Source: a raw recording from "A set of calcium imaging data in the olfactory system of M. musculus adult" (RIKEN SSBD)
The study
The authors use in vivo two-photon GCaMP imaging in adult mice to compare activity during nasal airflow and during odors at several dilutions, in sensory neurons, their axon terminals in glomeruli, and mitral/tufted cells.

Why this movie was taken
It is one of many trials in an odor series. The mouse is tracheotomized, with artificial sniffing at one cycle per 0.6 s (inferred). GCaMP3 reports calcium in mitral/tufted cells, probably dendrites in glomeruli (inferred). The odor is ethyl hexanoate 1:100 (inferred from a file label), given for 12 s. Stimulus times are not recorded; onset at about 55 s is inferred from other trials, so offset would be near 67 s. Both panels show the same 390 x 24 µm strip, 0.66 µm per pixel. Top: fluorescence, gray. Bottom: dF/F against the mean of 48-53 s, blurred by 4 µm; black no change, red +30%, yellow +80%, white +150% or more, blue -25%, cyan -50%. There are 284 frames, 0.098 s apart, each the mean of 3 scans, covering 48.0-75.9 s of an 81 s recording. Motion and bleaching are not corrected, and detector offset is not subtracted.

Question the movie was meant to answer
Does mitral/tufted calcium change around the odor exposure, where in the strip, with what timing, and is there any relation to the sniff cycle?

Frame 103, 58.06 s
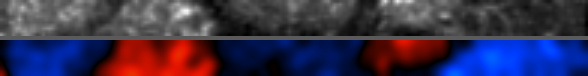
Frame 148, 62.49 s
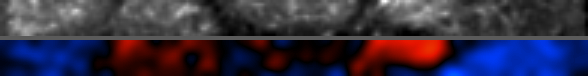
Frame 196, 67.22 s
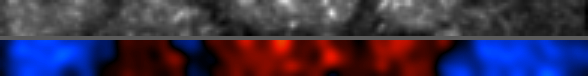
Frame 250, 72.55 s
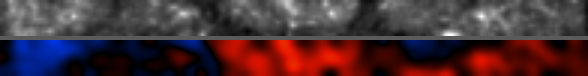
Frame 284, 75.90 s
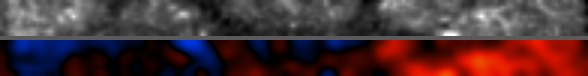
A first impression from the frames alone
Suppression deepens and the sniff rhythm vanishes when the inferred odor ends. During the odor plateau this territory sits about 8-20% below baseline and still cycles with the sniff. From about 67.2 s, when the odor should be leaving, it falls to about -25% and loses its 0.60 s rhythm for about 2 s. The far-end tufts do the opposite: they stop being suppressed over the same seconds. Simple removal of odor-evoked inhibition predicts recovery, so offset seems to unmask or trigger extra suppression here. Guesses: odor drive was partly offsetting inhibition; sensory neurons became briefly unresponsive to airflow after strong activation (initial peaks of 33-44%); or excitation of the middle tufts, which is high at this time, recruits lateral inhibition. According to the notes, repeats show it too.

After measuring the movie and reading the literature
One glomerulus goes quiet when the odor stops
In four of four trials of one recording field, one patch of smell-relay nerve endings in the mouse brain fell well below its resting calcium level and pulsed only weakly with the artificial sniffs for about two seconds when a 12-second odor apparently ended, while another patch kept pulsing.

Tests that could not be run come first: no valve record, blank trial, other odor duration, calcium-independent marker or sensory-terminal imaging exists here. The tie to odor offset and the cause are therefore inferred.

The event itself is seen in 4 of 4 trials of one field, with one odor. The mitral/tufted territory at the left of the strip is excited by the first odor sniffs, adapts, and keeps following each 0.60 s sniff. It then changes within one cycle: at the next expected peak it is already below the previous trough in 4/4. In main it falls to about -24% and sniff modulation drops from 5.9% to 1.5%. None of 43 earlier windows is as low, in any movie, and the gray panel agrees. "Vanishes" is too strong, and the prior suppression is marked only in main; the other trials sit near baseline just before the fall. Level and rhythm then return together over 4-6 s or more.

Two odor-excited territories collapse at 66.8-67.5 s in 4/4, which supports offset. Territory C stays above its baseline rhythm in 4/4, so the pump has not stopped. But B falls from its odor-time rhythm and E is below its baseline rhythm, so the effect is not proven local. The shift at offset is one pixel, in main only, and outlasts the effect; yet the pattern match of L dips at offset in 4/4, so a brief depth change is unlikely rather than excluded. The far-end tufts dip before they rebound, and afterwards recover in parallel with L (r 0.75-0.91).

The best account is after-suppression: odor builds a slow suppression and masks it with drive. This is the reader's first guess, and unresponsive sensory neurons are one possible site. Inhibition from the middle tufts is weak, since two shut off as suppression begins and the third is near baseline in one trial while suppression is deep; still, all four correlations with it are negative. Indicator compression is not the whole story: at matched levels rhythm is smaller after offset than during odor in every comparable bin, but the deepest level has no match.

Post-odor suppression in mitral/tufted glomeruli is known from PMC13066794, the nearest paper opened; PMC8474650 describes complex output glomeruli. What remains new in the passages I read is the near-loss of sniff following after the last odorized sniff, in one territory. The record has no paper text and the likely source paper could not be opened. I rate it a clear, repeatable new case of a known kind.

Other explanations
1. Lateral inhibition from the excited middle tufts (about 15%). B and D shut off as L falls, leaving C. C does not track L after offset: r -0.15, -0.41, -0.04, -0.67; in other2 C is only +1.8% (window mean from 69.2 s) while L is -21%. On the plateau L and C rise together, r 0.76-0.87. For this rival: all four post-offset correlations are negative, -0.67 in other4, and C does rise after offset. Unimaged glomeruli could inhibit L.
2. Simple removal of odor-evoked inhibition (below 5% for L): predicts recovery; L falls in 4/4. It may fit the rebound of E.
3. Motion or depth shift (about 5%). The 1-pixel shift at offset is seen in main only, and persists when L has recovered; other2, other3 and other4 show none at offset. Against me: the pattern match of L is lowest at offset in 4/4 (0.88-0.95, returning to 0.95-0.98 in the last window), as dimmer signal or a brief depth change would both give. A calcium-independent marker is missing. Bleaching does not fit, since L returns above baseline in 3 of 4.
4. Indicator compression at low calcium (about 10% as main reason for rhythm loss). The level-matched test in a check came out against it as a full account, but no plateau window lies below -20%, so the deepest second is untested. E also has a weak rhythm at about -20% during the odor.
5. Altered airflow when the valve switches (about 10%). C stays above its baseline amplitude in 4/4, but B and E are reduced in most movies, and no blank trial exists.

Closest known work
PMC13066794 (opened; nearest): mesoscale two-photon imaging of mitral/tufted glomerular dendrites, 5 s odors. ON-active glomeruli are suppressed after offset, ON-suppressed ones activated; it mentions suppression of glomeruli after offset and argues sensory adaptation alone is insufficient. Same: post-odor suppression, and rebound as in E. Left as new: the loss of sniff rhythm, which the passages read do not analyse, in a glomerulus already adapted to or below baseline.
PMC8474650 (opened): 62/500 output glomeruli with complex dynamics, including off responses and odor suppression; passages read do not describe deeper suppression at offset with rhythm loss.
PMC3610170 (opened): glomerular mitral/tufted calcium; warns that offset responses can reflect sniff changes. Here the 0.60 s rhythm is present in all movies.
PMC5719977 (opened): mitral cells adapt to continuous odor; passages read do not treat offset.
PMC13116878 (opened): basal glomerular activity partly airflow-driven (abstract); no offset result in the passage read.
PMC7378796 (abstract only): sniff-locking of sensory and mitral/tufted neurons. PMC3578271 (abstract only): juxtaglomerular cells code odor offset, a possible source of inhibition.

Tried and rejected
Raw-data handling: each frame averages 3 scans (about 0.1 s) and one sniff spans 6 frames, so averaging cannot erase the rhythm at one time only; the 4 µm blur mixes neighbours and may explain part of the remainder; no identical consecutive frames; saturation below 0.1%. The excerpt ends at 75.9 s, before main L fully recovers. The strip is 24 µm wide, so it samples only part of each glomerulus and hides unimaged neighbours.
Registration, sliding-window nulls and level-matching do not remove the effect. Sniff phase in L does not separate odor from airflow drive. C as source of inhibition is not supported. Searches on sensory post-stimulus suppression and odorless airflow responses did not settle the site. A last search could not run.

